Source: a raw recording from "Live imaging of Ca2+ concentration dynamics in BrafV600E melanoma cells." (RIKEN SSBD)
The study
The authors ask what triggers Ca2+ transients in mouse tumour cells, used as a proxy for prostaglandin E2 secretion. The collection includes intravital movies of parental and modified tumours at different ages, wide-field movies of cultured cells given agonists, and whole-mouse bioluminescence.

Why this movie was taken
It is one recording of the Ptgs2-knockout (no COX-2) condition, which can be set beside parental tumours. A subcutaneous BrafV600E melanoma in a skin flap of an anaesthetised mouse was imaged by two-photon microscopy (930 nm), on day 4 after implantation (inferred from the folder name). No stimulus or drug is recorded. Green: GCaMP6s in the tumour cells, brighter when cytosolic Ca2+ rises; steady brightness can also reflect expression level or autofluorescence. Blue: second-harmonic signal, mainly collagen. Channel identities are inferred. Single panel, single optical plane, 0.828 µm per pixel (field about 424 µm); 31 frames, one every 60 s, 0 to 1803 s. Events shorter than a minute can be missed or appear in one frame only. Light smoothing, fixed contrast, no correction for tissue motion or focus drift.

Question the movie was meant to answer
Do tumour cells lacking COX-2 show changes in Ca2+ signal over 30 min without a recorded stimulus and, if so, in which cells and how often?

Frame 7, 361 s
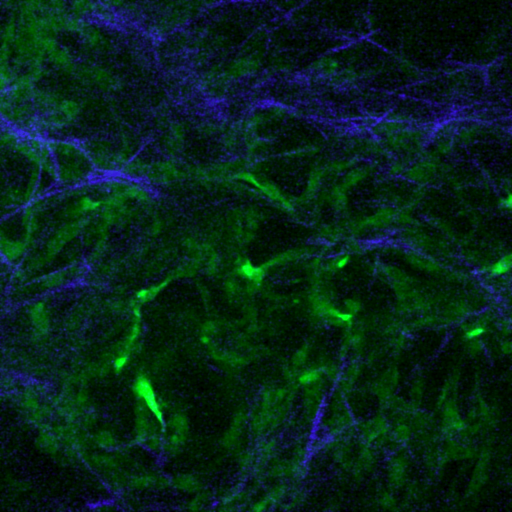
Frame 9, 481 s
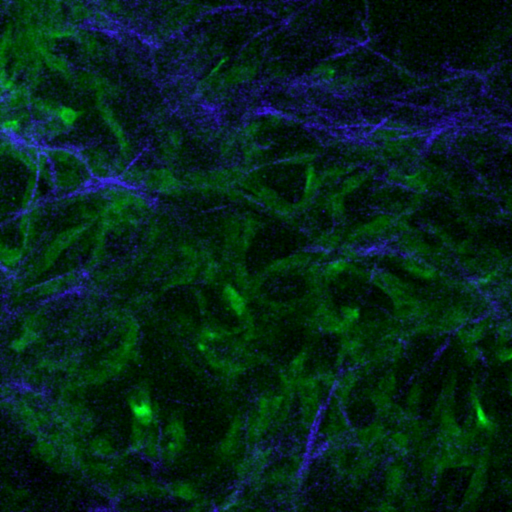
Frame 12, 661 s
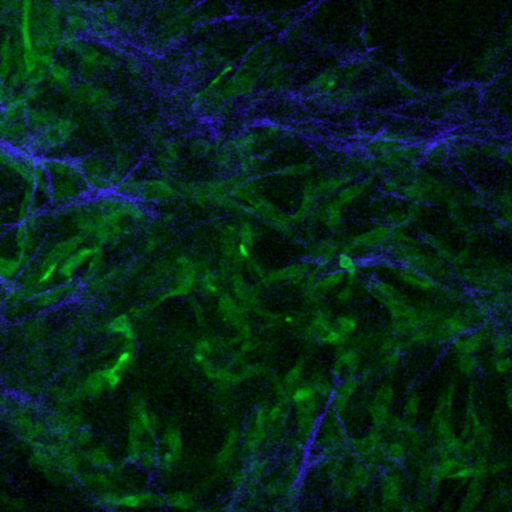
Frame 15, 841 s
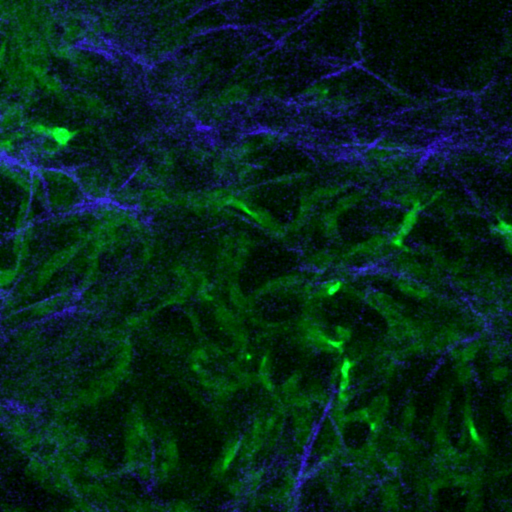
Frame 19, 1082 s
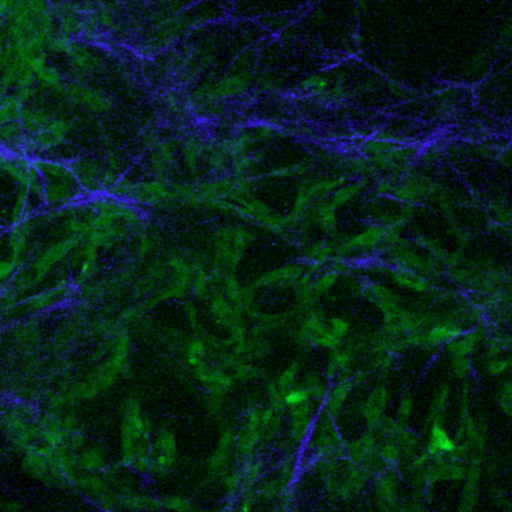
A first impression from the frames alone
A recurring group of cells may fire together on an 8-minute grid (361, 841, 1322, 1803 s). Seen: the cup-shaped cell and the elongated cell about 40 µm away are both bright at 361, 841 and 1322 s, and I see no other clear joint firing. The edge cell is bright at 361, 841 and 1803 s, the central process cell at 361, 1322 and 1803 s (also 0 and 721 s), and the upper-left spindle at 361 and 841 s (also 60 s). These busy minutes lie 480-481 s apart. The earlier notes called the busy minutes uneven because they included 0 s and compared the whole field rather than membership. Inference: a subset may share a slow input, such as a perfusion rhythm, a diffusible signal or gap-junction coupling, while most cells keep their own timing. The grid was picked after the fact from many possible cell pairs, and members drop out (the arch pair is not clearly bright at 1803 s), so chance remains a serious explanation.

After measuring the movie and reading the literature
Two tumour spots flash together; no group rhythm
In a mouse melanoma lacking COX-2, two nearby calcium-bright spots were bright together in the same three one-minute frames, eight minutes apart, but this is not reliably more than chance and there is no sign of a wider cell group keeping an eight-minute rhythm.

First, what speaks against the finding: the pair's coincidence is significant in only 4 of 8 segmentation settings, two of the five named cells at most share three frames, and the tests for a cause (vessel label, faster sampling, coupling blocker, other planes) cannot be run on these data.

Melanoma cells lacking COX-2 in this tumour flash brightly, often for a single one-minute frame. The first reader thought five of them formed a recurring group on an 8-minute beat (frames 7, 15, 23, 31). I registered the movie, which drifts by tens of pixels, and measured each cell.

One part is seen. A small elongated body and the rim of the cup-shaped structure, 45 um apart, both rise about four- to fivefold in frames 7, 15 and 23, also in unregistered frames. They are not identical: the rim stays up at frame 8 and is raised in the distorted first frame, and the body rises weakly at 22. The cup tip is a separate signal.

The group does not hold. The central cell fires at 1, 7, 13, 23 and 31, skipping 15. The edge cell fires at 7, 15 and 31, is faint at 23, and is clipped by the border early. The spindle may be two structures. The pair is silent at 31. Neither single-cell repeats nor population similarity peak at eight frames. Three cells on three or more nodes of some grid is ordinary for shifted traces (P=0.48; 0.14-0.30 at looser settings), whereas a planted five-cell grid is found. Busy frames are more uneven than shifted traces give (P=0.001-0.046), but declining activity and split cells contribute, and no 8-minute beat results.

Is the pair more than luck? In 4 of 8 settings its family-wise P is 0.030-0.038 against shifted traces and 0.027-0.080 when frame totals are kept. In the other four, the weak rise at 22 is scored as the onset and the match disappears. The number of near pairs sharing three onsets is as expected. The two spots may also be one cell crossing the plane; the gap between them does not light, which argues for two objects without proving it.

Two parental movies at the same rate show no such pair but have few active cells; the two faster ones were unusable. The source paper could not be opened. The nearest opened precedent is recurrent gap-junction-dependent Ca2+ communities in the fly lymph gland (PMC11032476). A shared pacemaker or perfusion rhythm is unsupported; a coupled pair is a small open possibility.

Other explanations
1) The pair is one cell cut twice by a single optical plane (about 20%). For: 45 um apart round one hole, each part extending toward the other; cells of comparable length seem present. Against: two points in the gap stay at baseline at 7, 15 and 23 (z -0.4 to 0.8); the rim is up at 8 without the body, and the body weakly at 22 without the rim. An out-of-plane link cannot be excluded.
2) Local coupling or diffusible signal (about 20%). For: three joint flashes. Against: the signal between them fires strongly at frame 6, not at 7, 15, 23; differing behaviour at 8 and 22; no clear neighbour excess. 60-s sampling gives no order.
3) Whole-field perfusion, breathing or focus rhythm (about 5%). For: frames 15 and 23 are busy and counts per frame uneven. Against: most cells do not join in; no lag-8 peak; frame 31 is quiet (3-4 onsets); the measured drift shows no obvious 8-frame pattern by eye (not formally tested).
4) Registration, smoothing or projection. The pair is seen in unregistered frames; single plane, so no projection overlay; light smoothing cannot join spots 45 um apart. Single-plane sectioning, border clipping (edge cell) and 60-s sampling could create apparent membership.

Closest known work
PMC11032476 (opened, passages), the nearest: recurring Ca2+ communities of 3-14 cells in the Drosophila lymph gland, gap-junction dependent, tested by spatial shuffling. Same: recurrent co-activity of small cell sets. Differs: ex vivo fly blood progenitors, many communities and perturbation; here one pair, no perturbation, not robust. What would be new is only the setting, a COX-2-null melanoma in vivo, and it is not established.
PMC10945702 (opened, passages): Ca2+ transients drive PGE2 discharge in MDCK cells; melanoma transients mentioned; no co-firing or rhythm in the passages returned.
PMC11496778 (opening only): PGE2 discharge from single cells after induced transients.
PMC6299091 (opening only): gap-junction-linked synchronized Ca2+ oscillations in feather mesenchyme.
Rhythmic hub cells in glioma are recalled from memory; not retrieved.

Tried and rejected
Five-cell grid and population lag-8 periodicity: rejected. General near-neighbour excess at 20-60 um: not shown. Pair significance: fails in 4 of 8 segmentation settings. Other strong repeats were mostly parts of one or touching cells, or far apart, e.g. about 170 um sharing frames 8, 14, 17, 26. Pruning at 15 um wrongly removed the elongated cell, so a check's pair test does not cover the target; checks do. Synchrony in the 6-s parental movies: brightness and focus jumps. A first sweep returned no output. Not runnable: order of firing, vessel or breathing signals, coupling blockers, other planes.

